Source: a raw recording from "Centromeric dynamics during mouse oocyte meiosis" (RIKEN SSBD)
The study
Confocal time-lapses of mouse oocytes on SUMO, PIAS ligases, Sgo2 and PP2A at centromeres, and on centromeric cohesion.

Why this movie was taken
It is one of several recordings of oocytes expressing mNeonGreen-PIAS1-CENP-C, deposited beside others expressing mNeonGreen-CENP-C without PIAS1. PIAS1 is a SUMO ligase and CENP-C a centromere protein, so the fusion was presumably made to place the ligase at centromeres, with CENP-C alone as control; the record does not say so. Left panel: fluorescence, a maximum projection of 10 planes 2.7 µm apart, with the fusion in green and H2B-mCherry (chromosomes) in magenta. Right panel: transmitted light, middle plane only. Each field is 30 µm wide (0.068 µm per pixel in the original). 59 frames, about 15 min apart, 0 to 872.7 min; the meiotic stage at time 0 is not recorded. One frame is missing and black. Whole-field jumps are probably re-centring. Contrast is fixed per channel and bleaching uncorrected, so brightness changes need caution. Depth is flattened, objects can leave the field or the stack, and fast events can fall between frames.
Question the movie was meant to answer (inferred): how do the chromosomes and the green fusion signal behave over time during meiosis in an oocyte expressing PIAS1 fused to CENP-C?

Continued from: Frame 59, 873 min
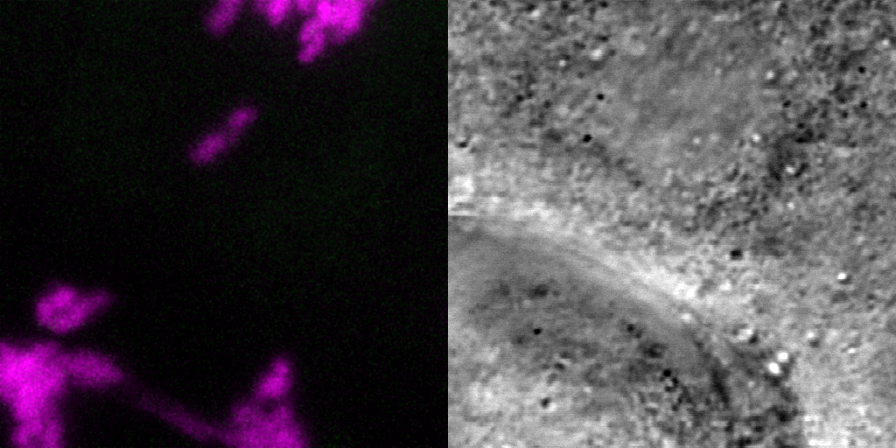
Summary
The oocyte segregated its homologues and entered meiosis II. It began in prophase I arrest, with an intact germinal vesicle and the fusion in about ten foci, probably clustered centromeres. The nuclear envelope broke down between 30 and 45 min, and bivalents condensed and scattered. From 135 min many carried paired centromere foci facing inward, probably around a microtubule mass. From about 226 min inner bivalents became rods with foci at opposite tips, as expected when opposite spindle poles pull on homologues still linked by arm cohesin. Several rods were near-parallel by 346–376 min, but no tight plate formed.

Anaphase I began between 406 and 421 min, presumably through separase. The two sets were about 19 µm apart by 466 min, with no visible laggards. One was enclosed in a rounded cell about 35 µm across, very probably a large first polar body. The oocyte's own chromosomes scattered by 542 min and regrouped into a loose meiosis II array by 617–632 min. It stayed undivided whenever in view, with strays, through 873 min. No nucleus visibly re-formed.

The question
The movie answers partly. Chromosome behaviour through meiosis I is clear: breakdown (30–45 min), prolonged prometaphase with incomplete alignment (to 406 min), then homologue separation (421–466 min). Meiosis II is only partly covered, because the field edge often cuts off the array. The fusion moves from clustered nuclear foci plus haze to centromeric foci with a coat on the arms (45–105 min). The arm signal then falls about sevenfold by 406 min while the foci roughly halve; arm signal also fades in CENP-C-only oocytes. After anaphase foci almost vanish from the polar body's chromosomes by 527 min, persist faintly in the oocyte to about 660 min, and are undetectable by 873 min. By the end, foci contrast was roughly 7–15% of its maximum in this and two sibling PIAS1 oocytes, against 40–60% in three CENP-C-only oocytes. Bleaching alone therefore explains the loss poorly, although imaging differed between some movies. SUMO and cohesin are unlabelled and sister chromatids unresolved, so these few oocytes suggest rather than establish a PIAS1 effect.

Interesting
1. Anaphase I began without a visible tight plate. In the frames I sampled, two sibling PIAS1 oocytes also divided at about the same time, one with a bivalent far off the spindle centre. Two CENP-C-only oocytes filmed in the same series aligned earlier and stayed undivided to the end. Mouse oocytes tolerate a few misaligned bivalents (PMC3898714), or the fusion may weaken the checkpoint or kinetochore attachment. I am fairly sure no plate was sampled, but unsure of the cause. Compare ligase-dead fusions using fast three-dimensional imaging, with Mad2 and cold-stable microtubule staining.

2. The oocyte's chromosomes scattered after anaphase I, and some still lay off the meiosis II array to the end. Both sibling PIAS1 oocytes scattered similarly, whereas the one CENP-C-only oocyte seen after division held a compact array. The strays could be misaligned dyads or single chromatids from early loss of centromeric cohesion. The scattering is clear; its cause is not. Count centromeres in chromosome spreads, stain REC8 and Sgo2, and compare controls.

3. The fusion left the polar body's chromosomes before the oocyte's, although H2B stayed at least as bright there, and those chromosomes became nearly static, joined by a thin chromatin thread. Falling CDK1 activity or protein turnover in the polar body could explain the loss, and entanglement or chromatin adhesion the thread. Confidence is moderate, since neither cell is seen whole. Whole-cell imaging with tubulin, membrane and CDK1 reporters, plus topoisomerase II inhibition, would test this.

